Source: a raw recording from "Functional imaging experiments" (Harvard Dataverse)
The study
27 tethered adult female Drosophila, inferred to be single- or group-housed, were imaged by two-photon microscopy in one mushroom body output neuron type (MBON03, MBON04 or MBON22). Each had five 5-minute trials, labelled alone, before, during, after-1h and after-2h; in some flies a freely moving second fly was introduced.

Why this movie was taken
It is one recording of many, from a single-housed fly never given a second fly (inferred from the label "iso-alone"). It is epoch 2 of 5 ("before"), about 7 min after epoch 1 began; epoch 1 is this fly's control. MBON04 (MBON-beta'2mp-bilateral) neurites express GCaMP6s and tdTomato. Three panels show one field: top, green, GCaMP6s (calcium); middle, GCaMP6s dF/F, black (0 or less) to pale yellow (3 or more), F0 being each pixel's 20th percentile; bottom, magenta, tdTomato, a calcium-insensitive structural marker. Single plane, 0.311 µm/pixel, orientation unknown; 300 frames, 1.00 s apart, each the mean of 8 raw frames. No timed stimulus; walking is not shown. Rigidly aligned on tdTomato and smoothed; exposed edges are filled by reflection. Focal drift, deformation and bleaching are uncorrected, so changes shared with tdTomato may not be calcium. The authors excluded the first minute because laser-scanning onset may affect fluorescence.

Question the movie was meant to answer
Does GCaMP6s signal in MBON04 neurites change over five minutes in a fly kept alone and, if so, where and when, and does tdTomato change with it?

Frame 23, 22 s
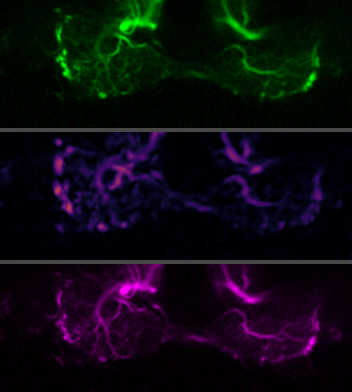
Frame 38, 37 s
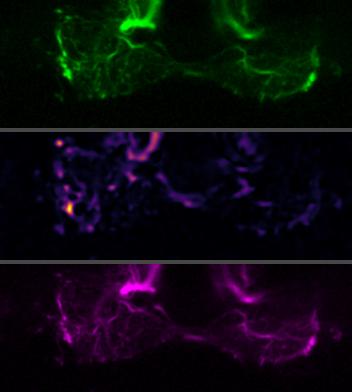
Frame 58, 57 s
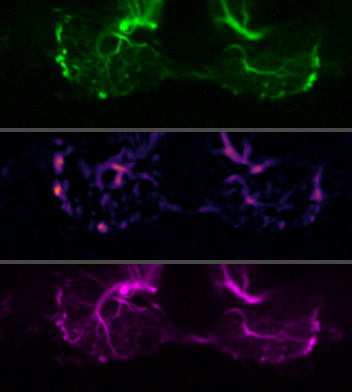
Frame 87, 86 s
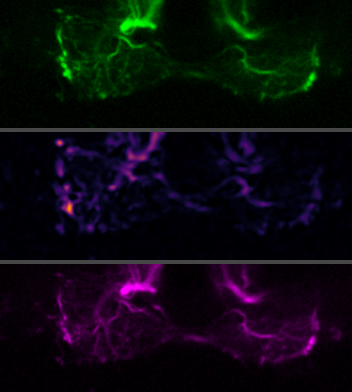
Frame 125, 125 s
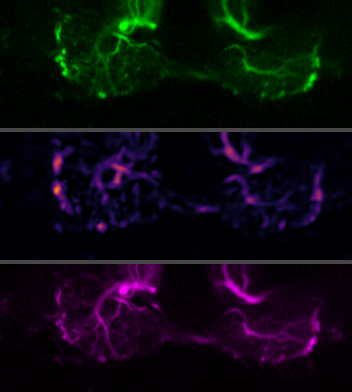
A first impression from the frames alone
Spontaneous bilateral MBON04 calcium transient while the tissue is still. Seen: the brain holds one depth from 57 to 81 s. At 68 s dF/F is still raised across fine branches on both sides compared with 76 s, while tdTomato looks nearly the same. My notes record a rise at 63 to 66 s of about 24% in fine branches, against 2 to 6% in tdTomato, subsiding by about 70 s. Established: each MBON04 sends axons to both hemispheres. Inference: this is a spontaneous burst or synaptic drive in a fly kept alone, and the cleanest calcium event here. A fly given a companion would have to exceed this baseline.

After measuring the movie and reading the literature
One brief two-sided calcium rise, fly alone
In one recording of one fly left alone, fine branches of a memory-related output neuron type on both sides of the brain brightened together for a few seconds while a structural marker changed little; this is probably real calcium activity, but its cause is unknown and equally brief events were not counted in the fly's four other recordings.

What is untested comes first: walking, raw frames, other flies and a calcium-insensitive green control were unavailable, so neither cause nor generality can be judged. This is one event in one fly.

MBON04 neurites do brighten briefly on both sides. The green/red ratio climbs from frame 64 (63 s), peaks at frame 66 (65 s) and returns by about frame 72, decaying in about 3 s. Against neighbouring frames with nearly the same tdTomato view, GCaMP6s rises 16-20% in fine branches, 36% in the midline tract and 45% in the curved process; tdTomato rises 2%, 2% and 6%. The reader's numbers hold, with two corrections: frame 74 departs from the 'one depth', and 68 s is on the falling phase.

Is it calcium? A laser or detector surge should lift all green structures, but the top-left trunk and the gap between arbors stay flat while background light falls in both channels; saturation does not explain the flat trunk. Focus is the serious rival. Red partly shares the green pattern (correlation 0.34), and the curved process is depth-sensitive. A model predicting green from all tdTomato views ranks this the largest two-sided rise of 283 frames, yet it only equals the 95% null, and a comparable fall occurs elsewhere. The midline and right arbor, where red barely moves, carry the argument. Smoothing exaggerates extent, and frame averaging could mix depths, but both would affect red. I put calcium at about 85%.

Does it repeat? Two-sided green-over-red rises above 10% occur in 3 of 4 other epochs, five in all. None had returned to baseline by 8-14 s, and some maps differ. So this fly shows repeated unprompted rises, but the brief form was counted once. Rises above 10% outnumber falls 6 to 1; at 7% the margin is 12 to 7, so weak events mean little. Left and right ratio changes are synchronous in all five movies, which bilateral axons, shared input or shared motion could each give.

The nearest known result is brain-wide activation during spontaneous walking, including glutamatergic neurons (PMC10168698). MBON04 is glutamatergic and grouped with wake-promoting output neurons (PMC4273436). Movement or arousal is therefore my leading explanation, inferred only. The dataset record reports no such event; its paper was not found. What is left as new is a single example in an identified cell type. Aligning the archive's treadmill record with raw frames would test the cause.

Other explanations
1. Focus or deformation (about 12%). For: the movie drifts; red shares part of the pattern (map correlation 0.34); curved process red +6.3% with reference sd 10%; depth-model result above; ratio ripples with tissue motion in epochs 4-5. Against: midline red +1.6% for green +36%; ratio rise barely correlates with view change, rho -0.03 to 0.12.
2. Laser, detector or stray light (about 2%). For: background light changes at frames 65-67. Against: it falls, in both channels; trunk and gap do not rise.
3. Chance selection (about 1%). Over five movies, 6 rises above 10% against 1 fall, but at the 7% threshold it is 12 rises against 7 falls, so small events are not trustworthy.
4. Processing. Smoothing spreads signal over neighbouring pixels and inflates apparent extent; 8-frame means could mix depths within 1 s; reflected edges make the far-left and far-right red patches unreliable. All act on tdTomato too, so they do not readily give a green-only midline rise. The dF/F panel was not used for measurement.
5. Cause, given calcium, untested: walking/arousal (about 60%), sensory input or internal bursts (about 40%). Background-light change, an unvalidated movement proxy, correlates weakly with rises (rho 0.17-0.23 in four movies, 0.02 in one).

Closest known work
PMC10168698 (Aimon 2023; passages opened), nearest: spontaneous walking bouts raise activity across the brain, including in glutamatergic neurons. Same: unprompted activity in a head-fixed fly. Differs: regional whole-brain imaging with behaviour scored; MBON04 not isolated in passages read. Left as new: one example in identified MBON04 neurites, without behaviour.
PMC7909955 (Li 2020; passages opened): MBON04 receives axo-axonal input from MBON01, MBON29 and MBON30. Anatomy only.
PMC4273436 (Aso 2014; passages opened): MBON04 is a glutamatergic cell grouped with wake-promoting MBONs. No resting calcium in passages read.
PMC4416108 (Owald 2015; searched within): odour-evoked imaging of M4/6 MBONs; the one hit concerned the odour protocol.
PMC7582864 (abstract only): gamma neurons respond to social experience; not MBON04 at rest.

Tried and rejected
Whole-movie depth matching and a ridge model of green on tdTomato components both shrink the event and leave other peaks; reported as counter-evidence, not discarded. The ridge model is unreliable in parts (its epoch 5 maximum, 0.252 at frame 28, coincides with poorly matched views). My first claim that the other epochs hold similar events was narrowed: none of the five counted rises returned to baseline by 8-14 s, and their maps differ (epoch 5 frame 120: 58% of pixels up, median +6.5%; epoch 4 frame 160: red up in 41% of pixels, map correlation 0.66; epoch 5 frame 258 not mapped). Epoch 4 frames 56-58 did return below baseline but was not in the strict list and ranked 8th, so not counted. Saturation as the cause of the flat trunk was rejected. Event rates were not compared: 101-157 of 300 frames per movie were testable.

